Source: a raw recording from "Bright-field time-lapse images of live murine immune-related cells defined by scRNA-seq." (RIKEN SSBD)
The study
The depositors filmed single live mouse cells, then isolated each with an automated cell picker and assigned its type by single-cell RNA sequencing. One set covers three cell lines (T cell, leukemia, hematopoietic progenitor), apparently imaged as a mixture (inferred from the file name); another covers primary blood CD4+ T, CD8+ T and B cells.

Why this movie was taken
It is one of many recordings pairing a cell's appearance with its sequenced type, and was not chosen for any event. This cell was assigned to the leukemia line. Greyscale bright field, one focal plane, Nikon Ti2-E, 20x objective; brightness is optical contrast and depends on focus, with no reporter. 30 frames, 1 min apart, 0 to 29 min. The field is a 32 x 32 µm crop, enlarged 4x to 0.08 µm per pixel, with fixed contrast. The crop appears re-centred on the cell in each frame (inferred), so travel cannot be read and neighbours or debris may shift. Any other cell in view is of unknown type. No treatment or stimulus is recorded; medium, temperature and substrate are unknown.

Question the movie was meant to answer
What do this cell's outline, size and internal texture look like over 29 min, and do they change?

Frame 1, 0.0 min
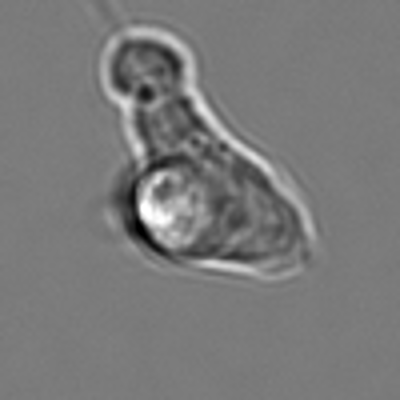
This is a single living mouse leukemia-line cell, a blood cell that can grow in suspension yet still crawl if it finds something to grip. In crawling leukocytes generally, actin polymerization pushes out a thin front, while myosin II squeezes the cortex and draws in the rear, often a knob called the uropod. The recording applies no known stimulus; it asks how much outline, size and internal texture change over 29 minutes in a cell whose type is known from its RNA.

The cell starts out strongly polarized, not round. It stretches roughly 24 µm, from a broad body through a neck to a rounded knob about 5 µm across. A faint strand running outward from the knob is probably a retraction fibre or membrane tether, which would make the knob the rear. The opposite end thins into a pale fringe, probably a lamella, suggesting attachment to the substrate. Dark granules in the neck and knob are likely vesicles or lipid droplets.

On one flank sits a grainy sphere about 6 µm wide with contrast opposite to the knob's, so it probably lies at a different height. It could be a raised lobe of this cell, a large vacuole, or a small cell or dying fragment attached or engulfed; one frame cannot decide. The nucleus is not clearly identifiable.

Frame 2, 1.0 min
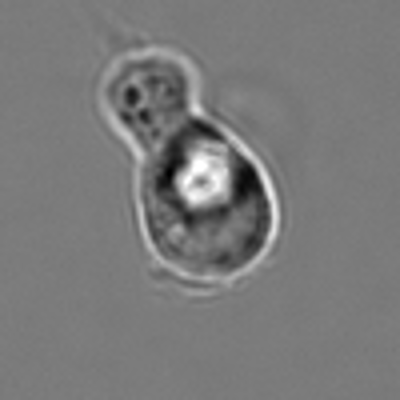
The cell has shortened and rounded its body while staying polarized, a fast reshaping for one minute. It goes from about 24 to 20 µm long: the pointed front has withdrawn, the body has become a smooth egg shape about 11 µm across, and the neck is now short and thick. Cortical actomyosin contraction, together with loss of grip at the front, would probably do this by pulling cytoplasm back into the body. The strand persists beyond the knob, still consistent with a tethered rear, and several dark granules now cluster in knob and neck, so the organelles there are being rearranged.

The bright structure no longer lies at the flank but over the middle of the body, more compact and ringed by dark. A raised lobe or bleb, refracting light like a lens, would explain such quick relocation and now seems the likelier reading, though a vacuole or engulfed body remains possible. A faint arc beside the neck may be an out-of-focus protrusion.

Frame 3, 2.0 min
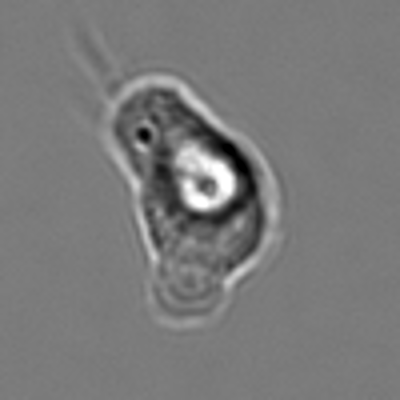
The cell has pushed out a new front, a rounded lobe about 6 µm wide and 4 µm long, at the end opposite the knob, where the earlier front had withdrawn. Its smooth, pale contour and abrupt shoulders fit a pressure-driven bleb or blunt lobopod: myosin II tension elsewhere would drive cytoplasm through a weak or detached patch of cortex. Actin-driven growth remains possible; the faint concentric rings in the lobe may be defocus.

At the same time the knob has lost its narrow neck and merged into a broad, tapering rear, as if the cell body were taking up its contents. The trailing strand is now clearer, strengthening the reading of this end as a tethered rear. One dark granule stays prominent there; the others have dispersed or left focus.

The bright structure stays mid-body, now comma-shaped around a dark centre. This persistence makes a brief bleb less likely, leaving a stable raised dome, vacuole or engulfed body.

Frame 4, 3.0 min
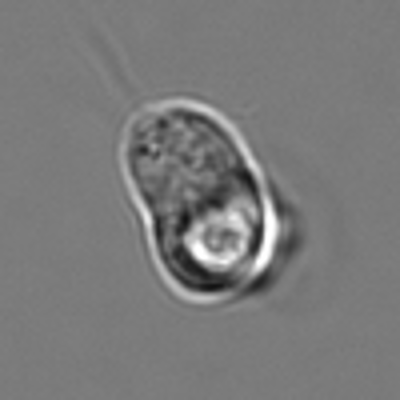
The cell has taken back its blunt front and compacted again, from about 20 to 17 µm long, into a smooth two-lobed shape with a shallow waist. Losing the lobe within a minute fits a bleb: in other cells, actin and myosin II reassemble under the detached membrane and pull it in. Equally, the body may have flowed forward and filled it.

The bright structure now lies about 5 µm from the front margin, down from about 12, mostly because the front shortened around it. It has become a ring with a grainy centre. That texture argues weakly against a clear vacuole and leaves a thick raised dome or an engulfed body, though focus also affects it.

Beside this end, a dark, blurred bulge with a faint outer arc projects from the flank, probably a new protrusion at another height, suggesting the front is being redirected. The rear has widened and its large granule is no longer distinct, but the strand persists, so polarity probably survives.

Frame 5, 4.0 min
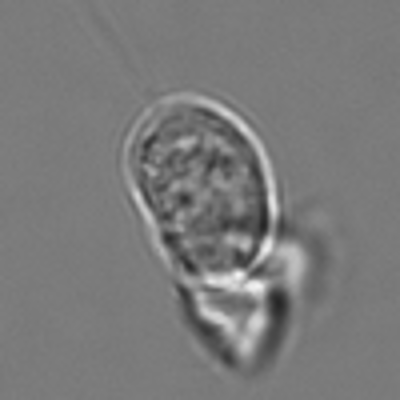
The cell now extends a tapered, wedge-like protrusion about 7 µm long from its front, taking its length from about 17 to 23 µm, while the body behind stays a smooth egg about 11 µm wide. As it appears, the ring vanishes from the body. The wedge has the same reversed contrast, pale inside and dark outside, so the simplest reading is that the ring was a protrusion seen nearly end-on above or below the body, which has now swung or stretched outward. That makes the vacuole or engulfed body of earlier notes unlikely, although an attached small cell shifting position remains possible.

Actin growth, or cytoplasm driven forward by cortical contraction, could extend the wedge, and poor grip would let it swing. The blurred flank bulge persists beside its base, so the front is probably multi-lobed. The rear is rounded, its strand fainter but present, so the front–rear axis holds.

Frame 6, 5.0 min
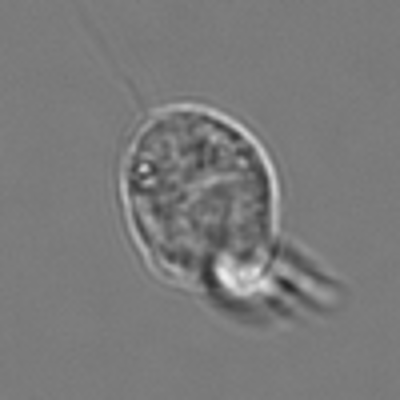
The cell has withdrawn its wedge and rounded up, while its front reorganises toward the flank. The body is now a plump oval about 14 by 12 µm. In place of the wedge, a compact bright knob overlaps the front margin, and narrow parallel ridges or fingers reach about 6 µm outward beside it, where the blurred bulge had been. The wedge may have tipped to be seen end-on again while the bulge lengthened, or the whole protrusion may have folded and swung. Both fit an actin-rich ruffle poorly anchored to the substrate; the blurred finger tips suggest another height. Repeated reshaping at this one pole favours a mobile protrusion, without excluding an attached cell.

At the opposite pole the strand is clearer and still joins the body, so the rear probably remains tethered. A refractile vesicle or droplet now stands out near one flank, and a pale curved line crosses mid-body, possibly a nuclear edge or fold. Organelle movement or focus could have exposed both.

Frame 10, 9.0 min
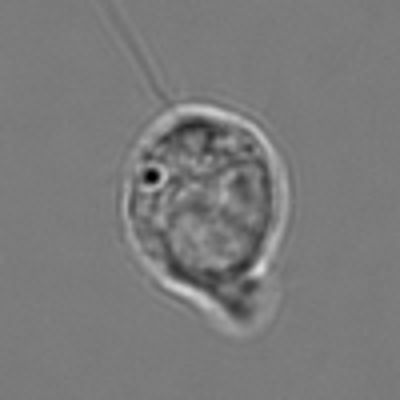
The cell is cycling its front through swelling, spreading, withdrawal and renewed extension, while the pole bearing the strand takes no visible part. By 6 min the compact knob had expanded into a broad bulb about 9 µm across; by 7 min this end had opened into two thin, ruffled lobes, one toward the flank. Both were largely gone by 8 min, leaving a smooth egg with a faint, blurred extension, and now a narrower front about 5 µm wide tapers outward, with dark granules entering its base. Cortical contraction probably drives cytoplasm into the bulb and actin spreads the lobes, which collapse without firm adhesion. No separate body remains at 8 min, making an attached cell still less likely.

The strand now joins the rear more sharply and still points the same way, supporting a persistent tether. A large rounded region, about 8 µm across, is probably the nucleus. The flank vesicle or droplet persists; its bright-to-dark switch probably reflects height, since the sharper interior also suggests a focus change.

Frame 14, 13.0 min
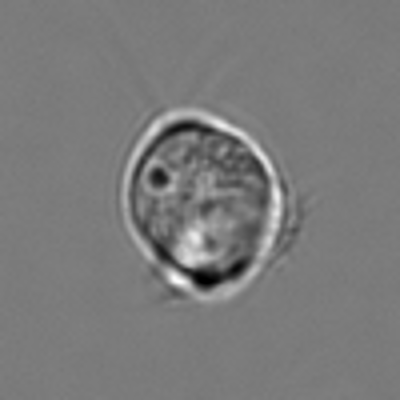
The cell loses its single dominant front and probes in several directions, which weakens my earlier front–rear reading. By 10 min the tapered front is gone, and a blurred ruffle about 6 µm wide has emerged at the tethered pole. That ruffle is lost within a minute, while a short stub and a finger-like ruffle appear at the opposite pole and flank. These then shrink to thin fringes, leaving a body about 14 by 12 µm. Competing patches of actin assembly, none stabilised by firm adhesion, would explain this switching while cortical tension keeps the body rounded.

A bead appears along the strand near the cell at 11 min, possibly membrane gathered on a slackening tether. By 13 min two faint strands diverge from this pole; the second could be a retraction fibre left by the lost ruffle. Their faintness may reflect height, so release is not shown.

The flank vesicle or droplet persists, but the nuclear outline is no longer clear. A new bright patch beside a dark crescent, opposite the tethers, may be another protrusion overlapping the body.

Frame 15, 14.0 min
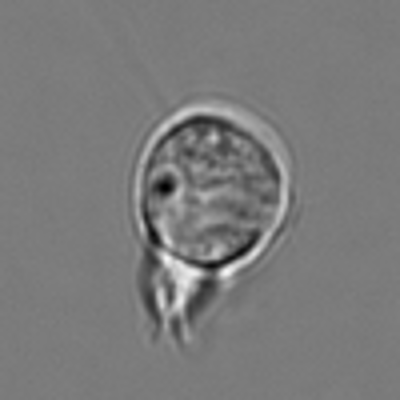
The cell has gathered its scattered probing into one dominant protrusion opposite the tether, so the front-rear axis I had weakened looks partly restored. A pleated ruffle about 7 µm long now fans from this pole and splits into narrow, blurred tips, while the fringe on the neighbouring flank has shrunk to a faint trace. The bright patch and heavy dark crescent inside this end have largely gone as the ruffle appeared, supporting the guess that they were a protrusion overlapping the body, now swung or extended outward. Actin-rich folds, with competing sites losing out, would explain the shape, and the blurred tips suggest they are raised rather than gripping.

The body has meanwhile shortened only slightly, from about 14 to 13 µm, with its width still near 12 µm. Cortical contraction, or the protrusion leaving its outline, could explain so small a change. Only one strand direction is still clear at the tethered pole; the diverging strand may have detached or left focus. A pale crescent beside that pole could be a thin lamella or shallow bleb. The flank vesicle or droplet stays put.

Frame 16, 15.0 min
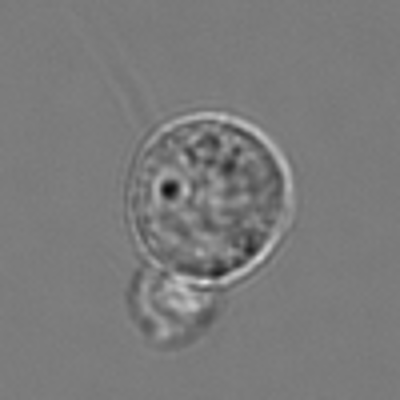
The cell has turned its pleated, pointed ruffle into one rounded lobe about 7 µm across, at the same pole and with similar reach. This resembles the bulb at 6 min, so the site is reused as its shape alternates between folded and swollen. Cytoplasm pushed in by cortical tension could inflate the folds; alternatively, the ruffle has curled and is now seen more face-on. The lobe's mottled interior fits either crumpled actin-rich membrane or granular cytoplasm, and its blurred margin suggests it still lies at another height.

The body outline has become nearly circular, widening from about 13 by 12 to 13.5 by 13 µm, perhaps by relaxing or settling. The thinner rim and crisper granules point to a focus shift, so true swelling is not shown. The pale crescent by the tethered pole has gone, as a transient lamella or bleb would.

The strand at that pole keeps its direction but now looks like two parallel lines, as one fibre out of focus would, or two fibres side by side. Neither line matches the strand that diverged at 13 min, which is still not visible. The flank vesicle or droplet stays put.

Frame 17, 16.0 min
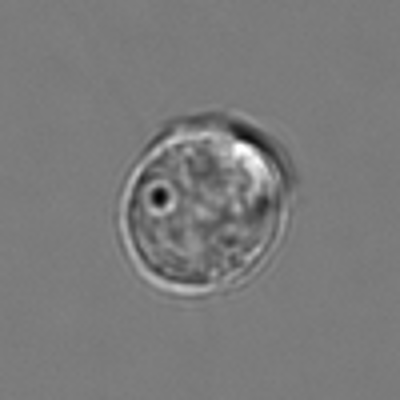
The cell has lost its dominant front within a minute and is building a new protrusion almost opposite, beside the tethered pole. The 7 µm lobe is gone, leaving a smooth margin where it stood. The opposite margin now carries a bright crescent about 5 µm long, edged by a dark rim that thins into a low fringe, probably a raised fold or shallow lobe seen partly over the body. The flank vesicle has barely moved, which argues against the whole cell turning and carrying the old lobe round. Retraction by cortical contraction, with actin assembly or cortical weakening at a new site, fits better. The front-rear axis I called partly restored at 14 min now looks short-lived.

The strand is very faint but still leaves the cell in the same direction, so the switch of front did not need a tether to let go. Its fading probably reflects height or focus, since granule contrast has changed as well. The body stays nearly circular at about 12 to 13 µm, with no clear size change.

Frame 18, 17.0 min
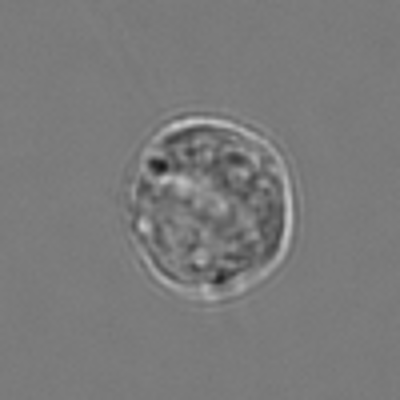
The cell has lost its new fold within a minute and now sits in one of its most compact, least protrusive states so far. A smooth, continuous rim replaces the crescent beside the tethered pole. The cortex has probably pulled the fold in, or the body has filled out beneath it, since that margin is now evenly rounded. The body is slightly oval, about 14 by 13 µm, so its shape has changed without clear evidence of a volume change. Only small irregularities remain along the flank and the margin opposite the lost fold, possibly tiny ruffles or blebs.

The interior has also rearranged: the dark, ringed flank vesicle is gone from its place, and an irregular dark body lies about 2 µm away, closer to the margin. If it is the same organelle, cytoplasmic flow or partial cell rotation could have carried it, though a focus change might reveal a different granule. The faint strand, seen as a parallel pair, keeps its earlier direction, so the tether was probably not released and any rotation of the cell was limited.

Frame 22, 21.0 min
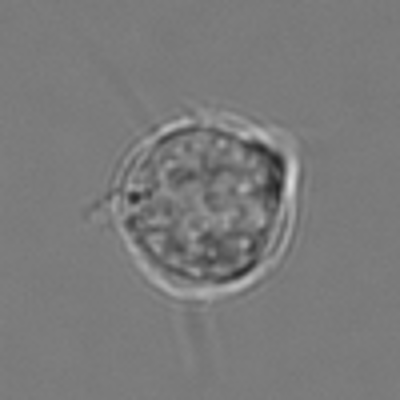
The cell has gone through another short cycle of protrusion without becoming lastingly polarized. It is still nearly round at 18 min. By 19 min it has pushed out a rounded bulb and a wedge on one side, reaching about 17 µm long, and by 20 min these have given way to a ruffle with fine spikes. By 21 min the ruffle has gone, leaving a dark crescent and thick rim at that site, probably folded cortex. Pressure-driven swelling followed by actin-rich folding would explain the order, with collapse because nothing gripped firmly.

The body returns to about 14 µm across, so there is no clear net growth. Dark granules keep to the side facing away from the protrusion, but two at 19 min make it unsafe to track one. Beside them a thin process about 3 µm long appears at 21 min, perhaps a filopodium or retraction fibre.

The strand at the tethered pole persists through this cycle, barely visible at 19 min. A second faint pair extends from the opposite side, plain at 20 min and stronger at 21 min. It may be held there by another tether or by fibres left when an earlier front withdrew, or have only now come into focus.

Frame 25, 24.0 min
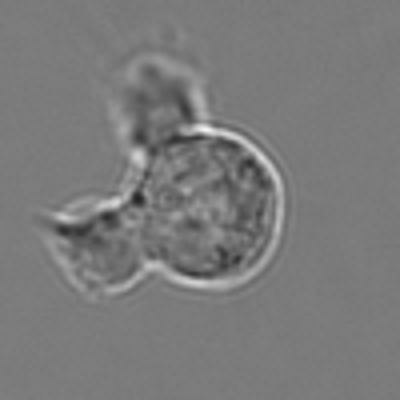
The cell now drives two large protrusions at once from its granule-bearing side, after a first attempt there collapsed. At 22 min it raises a rough, spiky ruffle about 6 µm long beside a smooth wedge. Both are withdrawn by 23 min, leaving a rounded body, dark folded margins and a short thin process. Within another minute two broad lobes, each about 6 to 8 µm long, emerge near the same sites, so local cortical weakness or actin-assembly machinery probably outlasts each collapse.

The body narrows by only about 1 µm, from roughly 13.5 to 12.5 µm, as the lobes fill. Contraction may be pushing cytoplasm into them, but the body was as narrow at 16 min without a large lobe, so focus or height could also account for it. One lobe ends in a sharp tip, perhaps pulled by actin or a brief attachment; the other is blurred, probably at another height.

A dark granule sits in the notch between the lobes, so granule position does not mark the rear, as my 21 min note might imply. The strand beyond the blurred lobe remains faintly visible, whereas the opposite pair fades from view.

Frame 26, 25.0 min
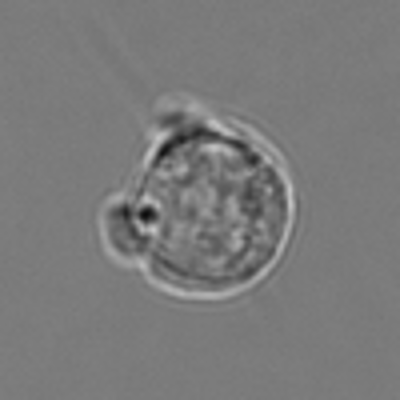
The cell pulls most of both protrusions back within a minute, and its body widens slightly, from about 12.5 to 13.5 µm. This reversal is in the direction expected if cytoplasm moves between body and lobes, without needing net growth, but a change of about 1 µm is no larger than shifts seen at other times, so it adds only weak support. The sharp-tipped lobe has become a smooth, rounded knob about 3-4 µm long. If its tip had gripped, that hold was brief. The blurred lobe is now a low cap about 2 µm high over a dark crescent, probably folded cortex. Actomyosin contraction within the lobes could drain them, perhaps as actin support at their edges failed.

The dark granule, probably the one from the notch, now sits just inside the body at the knob's base, about 1 µm from its former place; its bright halo suggests a height change. A thin second contour along the far flank may be a shallow membrane fold or bleb. The faint, doubled strand persists beyond the cap, so lobe withdrawal did not visibly release it.

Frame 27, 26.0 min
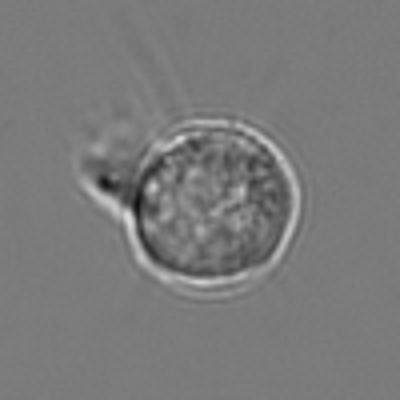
The cell has consolidated its two retreating lobes into one protrusion on the same side, emerging between their former sites. The knob and the low cap are gone, and a wedge about 5 µm long now leans outward, with one crisp edge and a blurred, veil-like opposite side that is probably a raised ruffle at another height. The lobes may have merged or swung together; alternatively, both collapsed and a new site won between them. Either way, this side keeps its capacity to protrude.

A dark granule now lies inside the wedge, about 2 µm beyond the body margin. If it is the one at the knob's base, it moved nearly 4 µm in a minute, which suggests cytoplasm flowing into the protrusion, though partial rotation could contribute.

The body stays round at about 13 µm, with an evenly curved margin where the cap's dark crescent lay, so that fold has probably smoothed out. The paired strands persist, slightly clearer, so this reshaping did not visibly release them.

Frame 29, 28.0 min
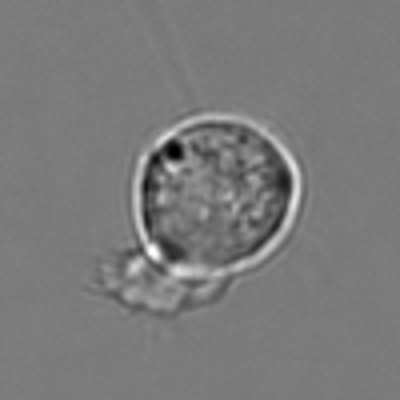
The cell inflates its wedge into a bulb, then abandons that site and spreads a ruffle next door. By 27 min the wedge has become a smooth bulb about 7 µm wide and 4 µm long, probably filled by cytoplasm under cortical tension. A minute later that margin is smooth, and a ragged veil with fine spikes spans about 12 µm of the adjacent flank. Its folds suggest actin-driven growth rather than pressure alone. A dark patch lay just inside this flank at 27 min, before the veil showed outside, so a fold or thickened cortex was probably already forming there.

A dark granule, probably the wedge's, sits at the bulb's neck and then about 3 µm farther into the body, consistent with returning cytoplasm. It moves around the margin away from the new veil while a dark patch on the far flank stays put, arguing against whole-cell rotation. The body remains about 13 µm across, and faint paired strands persist.

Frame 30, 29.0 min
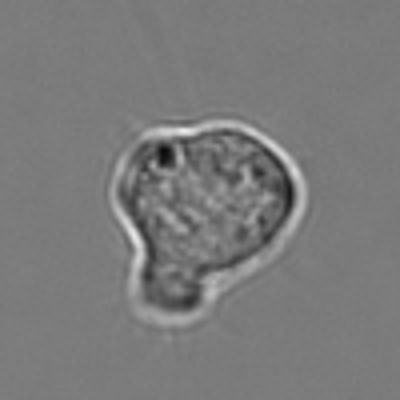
The cell turns its ragged veil into a smooth, blunt lobe about 5 µm wide and 4 µm long, and bulges at a second site. The veil's spikes and the dark patch beneath it are gone, and granular cytoplasm runs into the lobe without a visible boundary. Cortical tension probably drove cytoplasm into the folded membrane, although the veil could have collapsed and a new lobe replaced it. At 19-20 min swelling preceded ruffling; here the order is reversed, so the two modes follow no fixed sequence.

The granule-bearing flank now forms a shoulder about 2 µm high. A faint inner contour lies beneath its membrane, as older cortex would in a bleb, though a fold would look similar. The granule barely shifts.

The body becomes about 15 by 12 µm, from 13 µm and round, without clear growth. Faint paired strands persist. Over 29 minutes the cell repeatedly changed its outline and rearranged its interior, without settling on a lasting front.

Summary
The cell behaves like a contractile cortex around mobile cytoplasm, with protrusions that often form, change shape or collapse between frames one minute apart. Their true lifetimes are not resolved: in other cells a bleb expands in about 10-30 s and retracts over 1-2 min (PMC4632591). Myosin-driven tension probably inflates smooth lobes and actin assembly probably spreads the folded ruffles, but neither protein is labelled.

It began polarized and stretched, about 24 µm long, with a knob at its strand-bearing end (0 min). It then shortened and took up the knob while its opposite pole cycled through a lobe, a wedge, a bulb and ruffles (1-9 min). Probing next spread to several sites (10-13 min), before a ruffle and lobe returned opposite the strand (14-15 min). That front vanished and the cell became compact (16-18 min). Renewed protrusion peaked with two large lobes around a smaller body (24 min), then passed through a wedge, bulb and veil to a blunt lobe (25-29 min). Little firm adhesion would explain why no front lasted, though adhesion was not measured.

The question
The movie answers partly. Outline changes are clear: the cell is elongated at 0 min, egg-shaped with a wedge at 4 min, nearly circular with one lobe at 15 min, two-lobed at 24 min and blunt-lobed at 29 min. Size is less certain. The body mostly measured 12-15 µm across with no clear net growth. It narrowed by about 1 µm as lobes filled at 24 min and widened again at 25 min, but it was as narrow at 16 min without a large lobe, so focus could explain such changes, and one focal plane cannot give volume. Internal texture stays granular, and dark granules rearrange (16-17 and 25-28 min), but focus also alters their contrast. The nucleus is never securely outlined. One cell cannot show what typifies the leukemia line.

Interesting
1. Protrusions recur at nearby sites after collapsing (22-26 min), and swelling can precede folding (6-7 and 19-20 min) or follow it (14-15 and 28-29 min). A local cortical weakness or actin machinery may outlast each collapse. Recurrence is fairly certain; mechanism is not. Faster imaging of labelled actin, myosin and membrane, with myosin or Arp2/3 inhibition, would test it.

2. The cell lost its initial elongated polarity and did not regain it stably. Of two other leukemia-line cells from this dataset that start with a knob, one keeps it for all 29 min while the other draws it in within a few minutes and rounds up, so imaging does not by itself abolish polarity. Weak adhesion, spontaneous switching, or handling and light stress remain possible. In leukemic T cells, microtubule disruption destabilises the uropod and favours blebbing through RhoA and ROCK (PMC2808253), so a shift in that pathway is another candidate. The loss is clear, its cause unknown. Compare adhesive and non-adhesive surfaces, light doses, and ROCK inhibition, in longer recordings.

3. One faint strand stays at the same pole from 0 to 29 min, faintest at 16-19 min, and turns by only about 20 degrees while fronts come and go. A second, opposite pair is plain only at 20-23 min. They may be retraction fibres or membrane tethers that limit rotation. I am fairly sure that the main strand persists, but not of its identity; its doubling could be defocus of one fibre. Focus stacks, membrane dye and laser cutting would distinguish these possibilities.

